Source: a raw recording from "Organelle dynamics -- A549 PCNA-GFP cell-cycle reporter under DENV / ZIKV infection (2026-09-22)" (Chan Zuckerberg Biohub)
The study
Live A549 human lung adenocarcinoma cells, endogenously tagged with PCNA-GFP, were left uninfected or infected with Dengue or Zika virus at MOI 5 (70,000 cells seeded per well) and imaged in 3D on a light-sheet and label-free microscope. There are 28 fields per condition, one well each; fields of one well can overlap, so they are not independent replicates.

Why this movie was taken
It is one of the Zika virus fields, collected for comparison with uninfected (C2) and Dengue (C3) wells. It was not chosen for what it shows and may be uneventful. Left: PCNA-GFP in white, a reporter of DNA replication foci in S phase. Right: label-free phase of the same field, one plane. No channel reports which cells are infected. 91 frames, 30 min apart, from 3 h to 48 h after infection; virus was added before filming. 0.227 µm per pixel. The fluorescence is a projection that may not span the cells' whole depth, shown with gamma 0.55 and fixed contrast; the brightest parts can saturate. Bleaching, drift and focus are uncorrected.

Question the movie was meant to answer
How do PCNA distribution, cell-cycle progression and cell appearance behave over time in a Zika-exposed culture, and do they differ from uninfected or Dengue-exposed cells?

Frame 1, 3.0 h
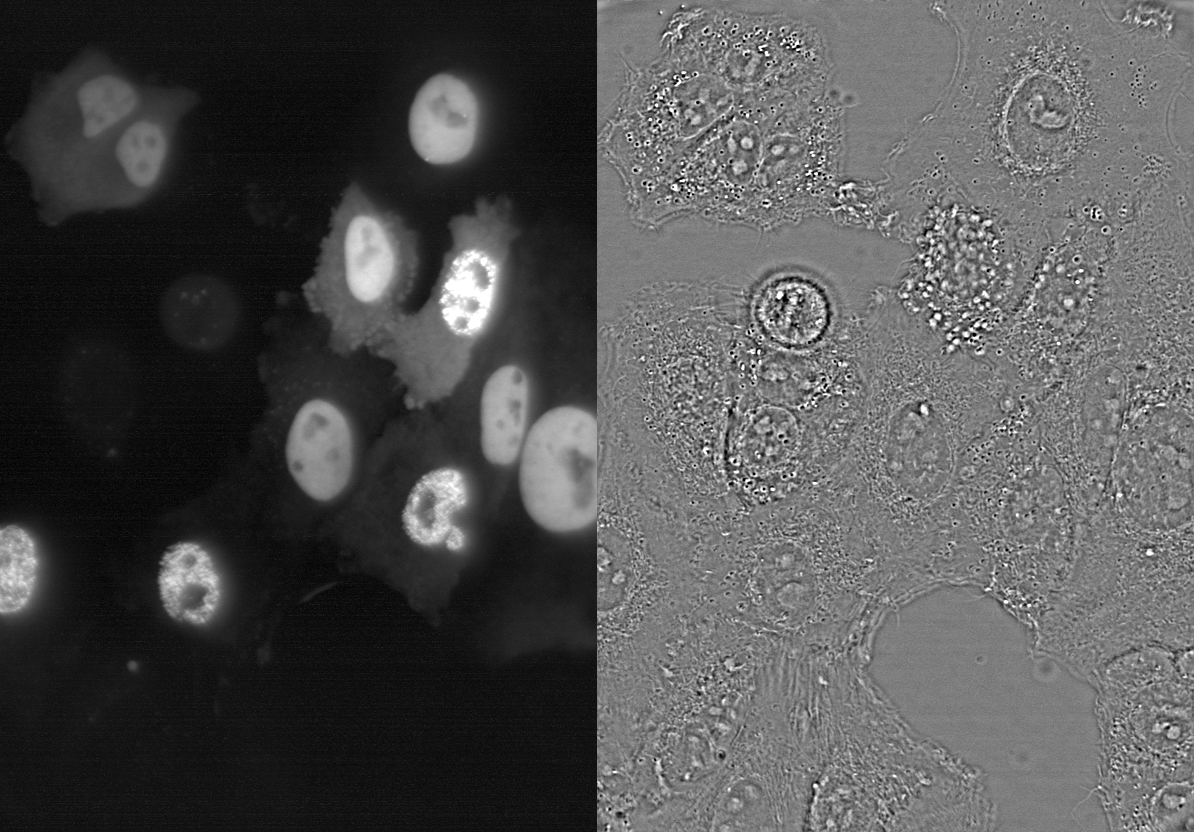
PCNA is the sliding clamp that encircles DNA and tethers polymerases at replication forks, so its distribution tracks the cell cycle in these A549 lung carcinoma cells. It is diffuse in the nucleus in G1 and G2, gathers into foci in S phase, and spreads through the cell when the envelope breaks down in mitosis. Zika is an RNA virus that replicates on ER membranes and does not need host DNA synthesis. The experiment asks whether exposure to it still disturbs cycling, nuclear organisation or cell health.

At 3 h the culture is cycling asynchronously. Four labelled nuclei are replicating, with dense PCNA foci spread through the nucleoplasm and sparing the nucleoli; one is deeply indented with a small attached lobe that also carries foci. Others hold diffuse PCNA, so they are outside S phase, though one frame cannot separate G1 from G2. Several cells also carry cytoplasmic PCNA, and many nuclei visible in phase have little or no signal, so reporter level varies and dim cells cannot be staged.

Most cells are flat and spread. One weakly labelled cell is rounded, either mitotic or detaching, and another is packed with refractile granules, perhaps lipid droplets or vacuoles. Neither identifies infection, and 3 h is probably too early for virus-induced damage.

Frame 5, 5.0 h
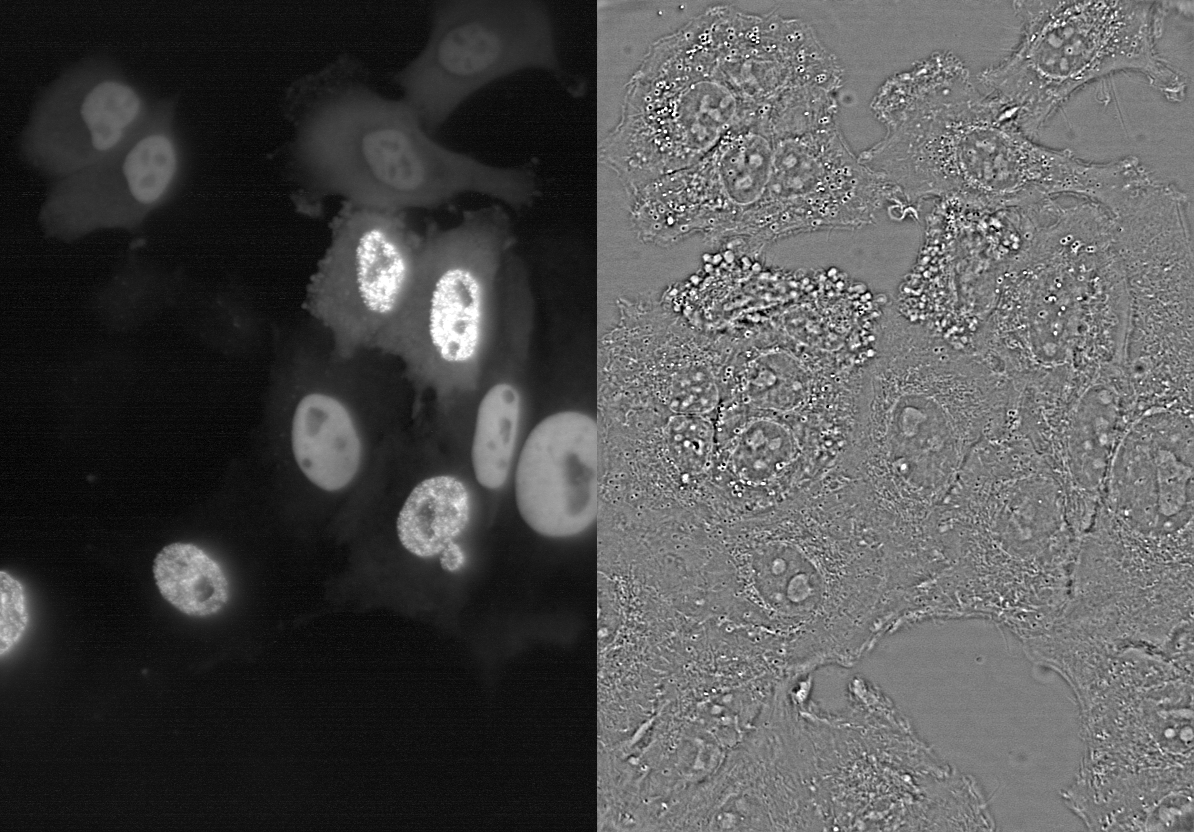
The culture is still moving through the cell cycle, so Zika exposure has not stopped division or S-phase entry by 5 h. The weakly labelled rounded cell was mitotic, not detaching: it is two daughters by 3.5 h, and a dim neighbour is pinching in two at the same time.

A brightly labelled cell in the upper part of the field shows it most clearly. Its intact nucleus at 3.5 h was evidently in G2. By 4 h it has rounded up, with PCNA spread through the cell and excluded from the metaphase plate; by 4.5 h its daughters are joined by a thin bridge. PCNA is only modestly concentrated in their nuclei at 5 h, probably because re-import is incomplete.

The granule-covered cell switches from diffuse PCNA to dense foci between 3.5 and 4 h, so it was in G1 and has started replicating. Its margin bears PCNA-filled knobs, so the "granules" are at least partly surface blebs rather than lipid droplets. The newly divided daughters look similar, yet the blebbing has not prevented S-phase entry.

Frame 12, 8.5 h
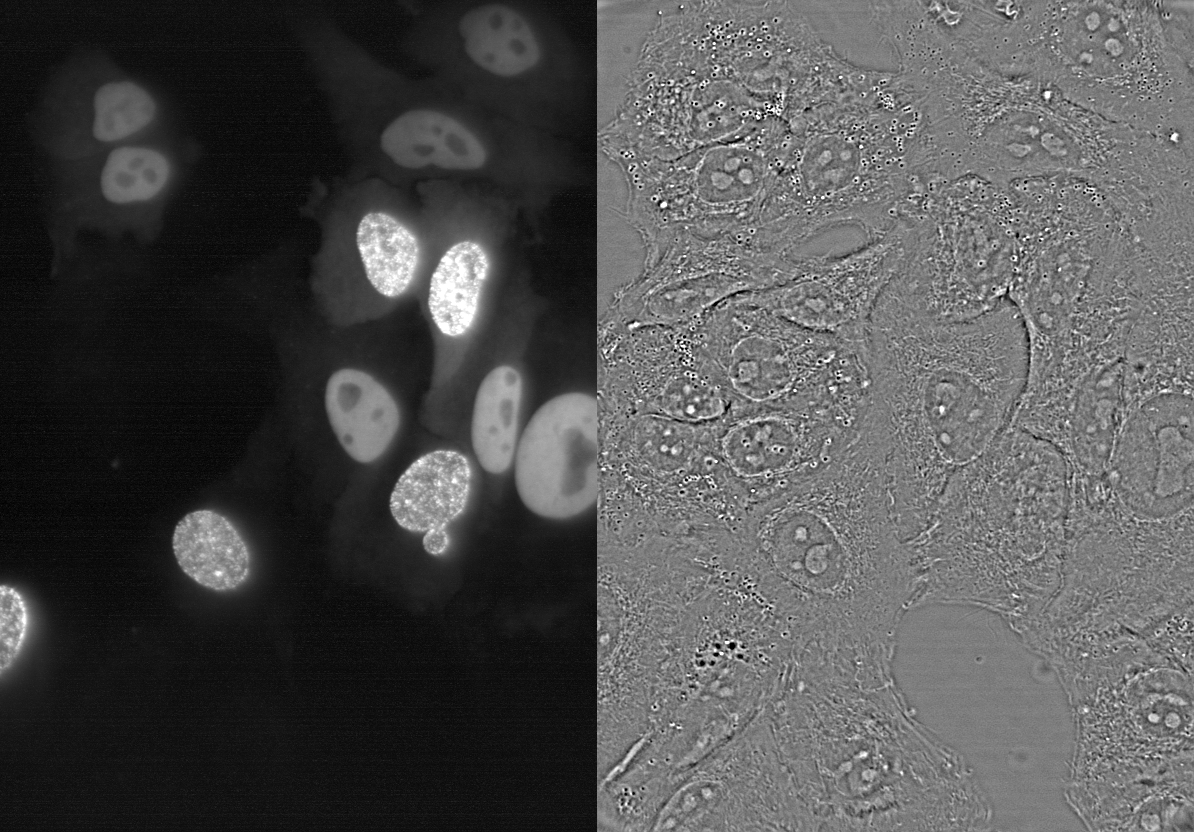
The replicating cells are advancing through S phase, and the cells that divided earlier are settling into G1. In the lobed nucleus and the one toward the lower left, the PCNA foci have become more discrete, and the nucleolar gaps have largely filled in. Phase still shows nucleoli in the latter, so forks have probably moved to chromatin at the nucleolar surface, as in mid-to-late S, although nuclear flattening or rotation could contribute. The lobe still carries foci, so its DNA is replicating too. The cell that began S near 4 h still has dense foci, in a larger nucleus.

In the bright mother's two daughters, nuclei enlarge and PCNA builds up relative to the cytoplasm, which supports the suggestion of incomplete re-import at 5 h.

Blebs disappear from the daughters and from the replicating granule-covered cell as they flatten, mostly by 7–7.5 h. That favours post-mitotic respreading over apoptosis. The smooth, diffuse nuclei remain unchanged and unstaged. No clear virus-induced damage is visible.

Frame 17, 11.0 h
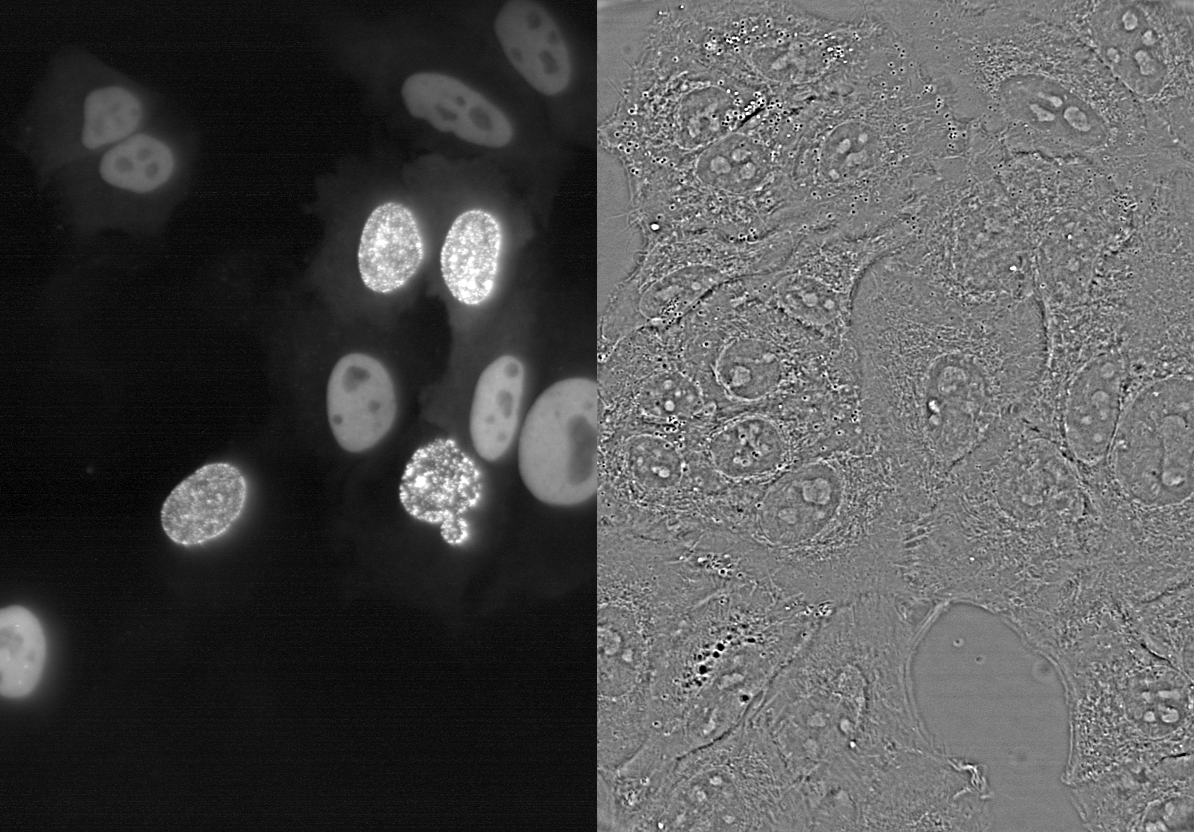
Cells are now completing S phase, so genome duplication is running to its end in this Zika-exposed culture. The nucleus at the left edge shows it first: PCNA gathers into a few large foci by 10 h, most disperse by 10.5 h, and by 11 h it is largely diffuse with faint residual spots and nucleolar gaps visible again. Its clamps have probably been unloaded as the last late-replicating heterochromatin was copied, placing it at the S/G2 transition.

The lobed nucleus follows, its foci coarsening into large, separated clusters from about 10 h, as expected in late S. The lobe's foci coarsen too, suggesting a shared replication programme. The oval nucleus lower in the field develops a PCNA rim at the nuclear edge, which fits mid-S replication of peripheral chromatin. The two brightest nuclei still carry dense foci, one about 7 h after starting.

The nuclei that were smooth and diffuse have not entered S. No labelled cell divides, and no clear cytopathic change appears.

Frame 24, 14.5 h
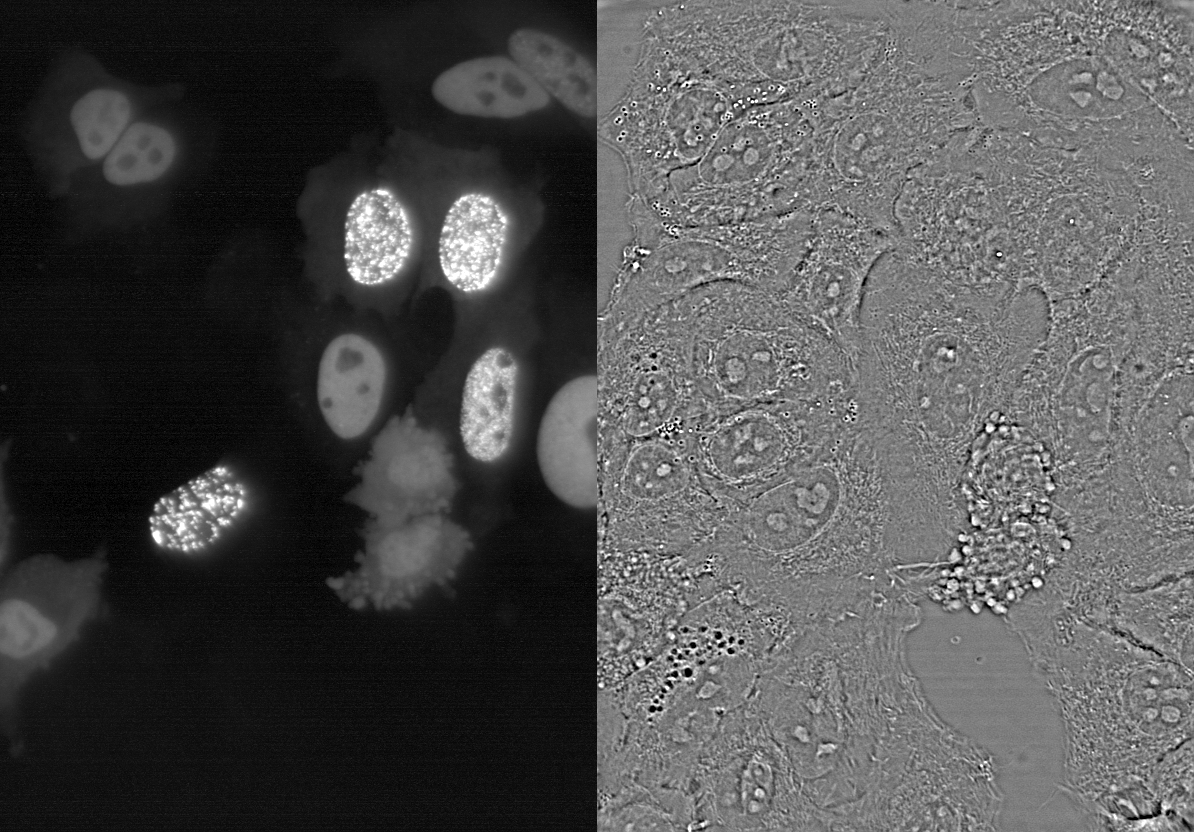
Two labelled cells now complete the step from S phase into division, so genome duplication in this Zika-exposed culture can still lead to mitosis. The lobed nucleus's foci coarsen until 12 h and are gone by 12.5 h from both main body and lobe, fitting their shared replication programme. By 14 h the cell has rounded, with released PCNA excluded from a metaphase plate; by 14.5 h it is two daughters. G2 thus lasted under 2 h, with no sign of prolonged checkpoint arrest. The left-edge cell rounds by 13 h, and at 13.5 h a blebbing daughter with a re-forming nucleus spreads into the field, which confirms its S/G2 staging. The new daughters' blebs match those seen after the earlier division, so they need not mean apoptosis.

The elongated nucleus gains foci between 11 and 11.5 h, revealing that it was in G1. The upper-right nucleus, one of the bright mother's daughters, follows at 12 h, about 7.5 h after its birth, but its foci fade over the next 2 h without coarsening, while its sister stays diffuse. The lower-left oval reaches late S as its foci coarsen, while the bright pair still replicates, one for over 10 h. The central and large right-hand nuclei remain diffuse and unstaged.

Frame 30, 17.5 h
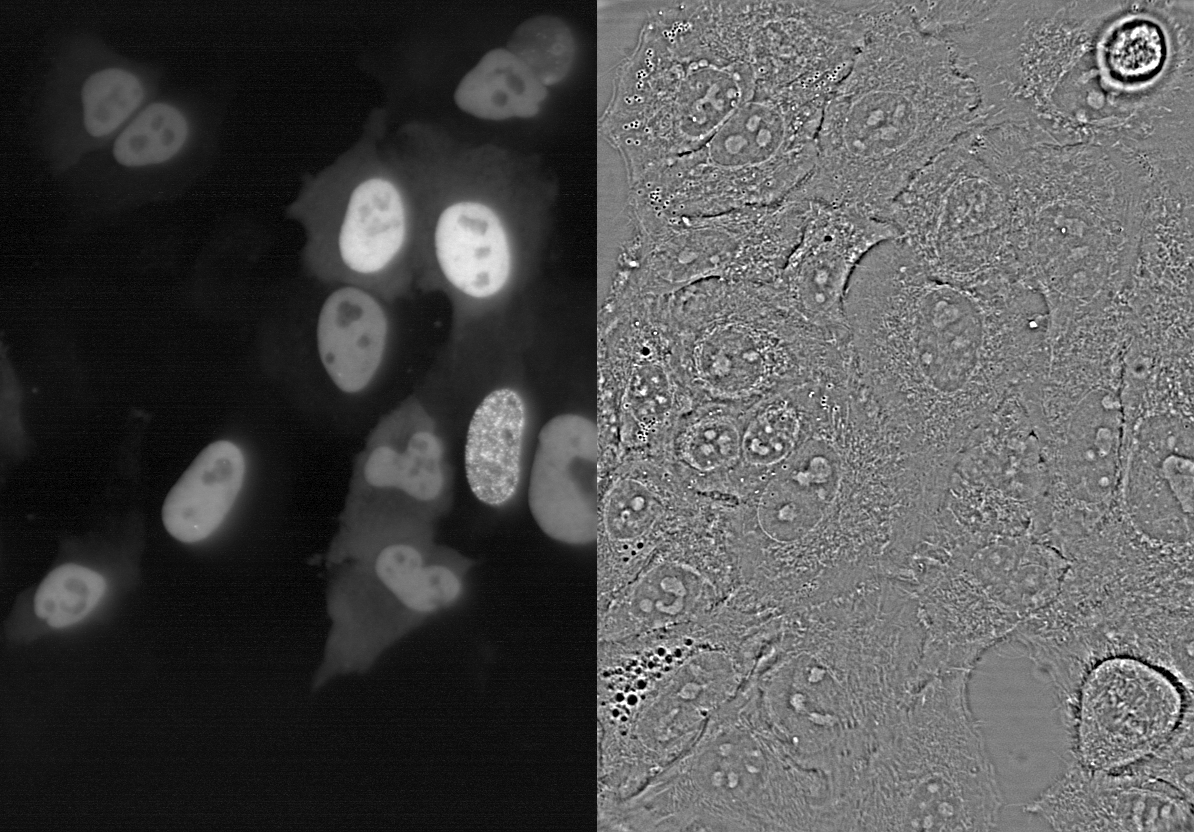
The long S phases are finishing, and the first labelled cell has probably begun to die. The lower-left oval loses nearly all its foci between 14.5 and 15.5 h. The bright pair follows, its foci merging into large late-S clusters before dispersing by 17 and 17.5 h. The one that began near 4 h therefore replicated for about 13 h, long beside HeLa cells (about 7 h; PMC3447815) but within the 12.5–16 h of uninfected cells followed in this experiment, so the length alone shows no effect of Zika. All three are now probably in G2, and the elongated nucleus still replicates.

At the upper right, the cell that entered S at 12 h and whose foci had faded rounds up and blebs violently by 15 h, then shrinks into a refractile body with weak PCNA. Collapse within 3 h of starting S argues against mitosis and suggests apoptosis after replication faltered, of unknown cause; its sister survives beside it.

Division continues: an unlabelled central cell splits by 16 h, and another rounds up at lower right by 17.5 h, possibly for mitosis. The daughters of the lobed cell respread without blebs, but both rebuild lobed nuclei, so the mother's nuclear defect was evidently not corrected by division.

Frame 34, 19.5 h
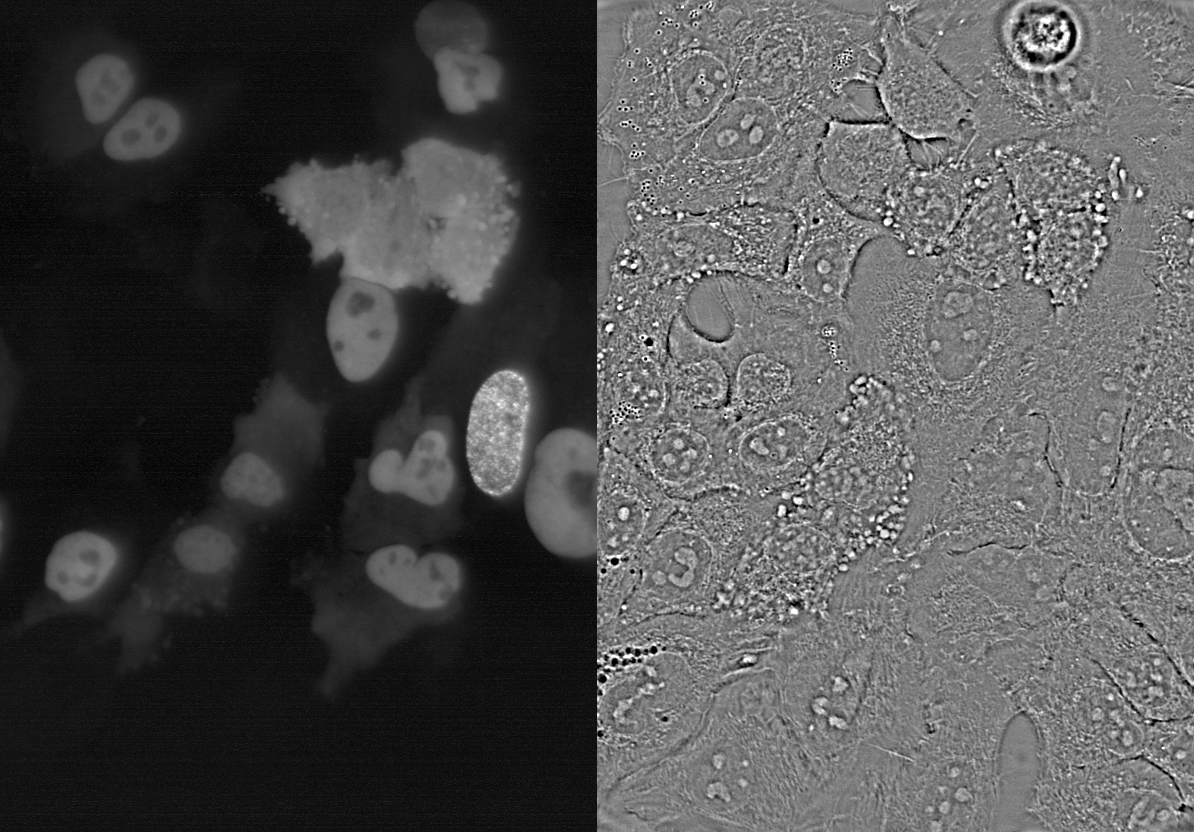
The three labelled cells staged as G2 have all divided, so finishing S phase, even after about 13 h of replication in one of them, did not block mitosis in this Zika-exposed culture. The left cell of the bright pair is in prophase at 18 h, its nucleus contracting and its nucleolar gaps fading, and is two daughters by 18.5 h. Its partner has lost its nuclear envelope by then and splits by 19 h, as does the lower-left cell. That cell spent about 3.5 h between losing nearly all its foci and dividing, against about 1.5–2 h for the bright pair.

The lower-left daughters re-concentrate PCNA in their nuclei by 19.5 h, while the bright daughters remain nearly uniform, perhaps because they have more PCNA to import. Both sets bleb while respreading, as after earlier divisions.

Two unlabelled cells also round up and divide. The elongated nucleus is still replicating about 8 h after starting, and the presumed apoptotic cell remains a refractile body. This is active cycling without widespread cytopathic change.

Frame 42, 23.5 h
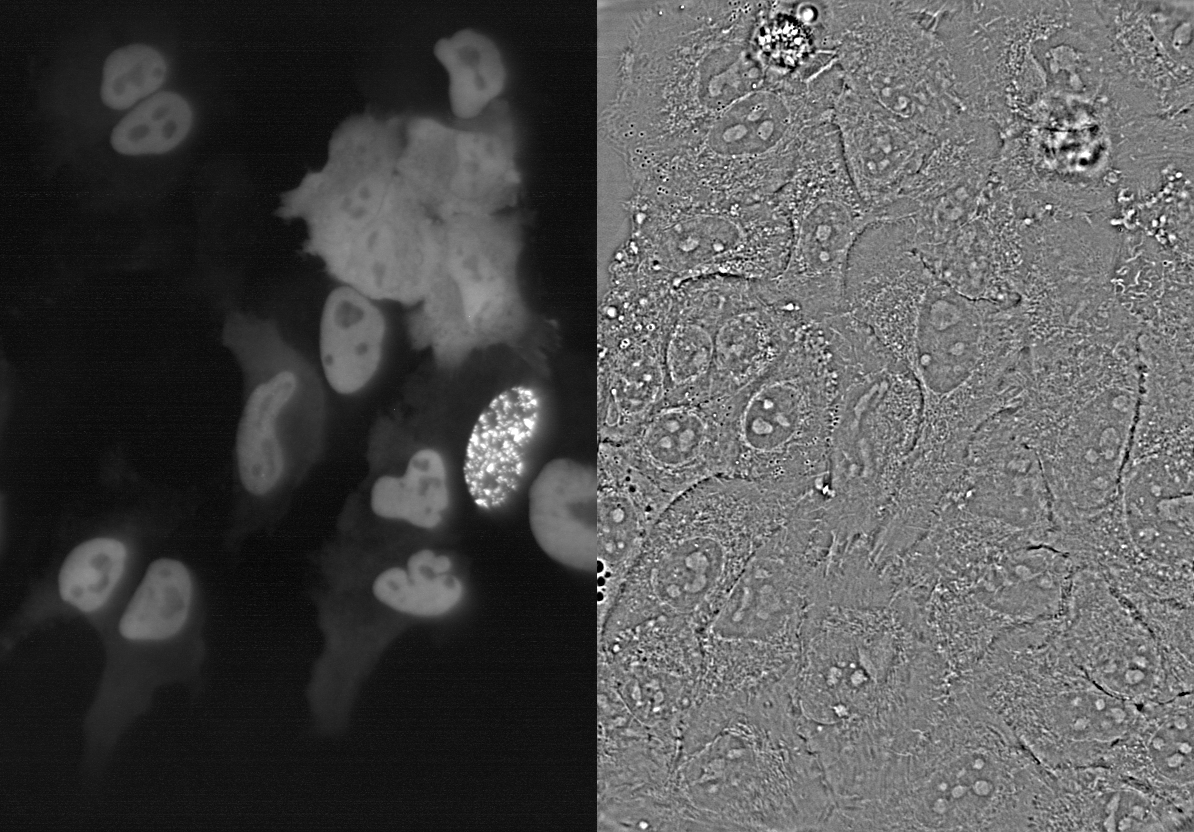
The elongated nucleus is now in late S. Its fine foci coarsen steadily into large, bright clusters by 23.5 h, consistent with a shift to heterochromatin, and about 12 h after it began replicating. Uninfected cells in this experiment follow the same course over 12.5–16 h, so this long S phase is normal for the line.

The lower-left daughters lose their blebs by about 21 h as they flatten, and their nuclei enlarge around reappearing nucleolar gaps. One stretches into a bent, furrowed shape, probably as the spreading cell deforms it. The bright daughters spread too and nucleolar gaps emerge, yet PCNA remains nearly even between nucleus and cytoplasm over 4 h after division. An uninfected sister pair does the same for about 10 h, so this need not reflect Zika; excess PCNA, or overlying cytoplasm in the projection, may explain it.

The presumed apoptotic body fragments by 21 h and its weak PCNA vanishes by 23 h, perhaps through membrane rupture. An unlabelled cell beside the upper-left pair blebs violently at 22 h and shrinks into a refractile body, probably a second death. An unlabelled cell at the lower left retracts at 21 h and then gives way to blebbing, spreading cells, probably after dividing. Other cells remain well spread, and no labelled cell divides.

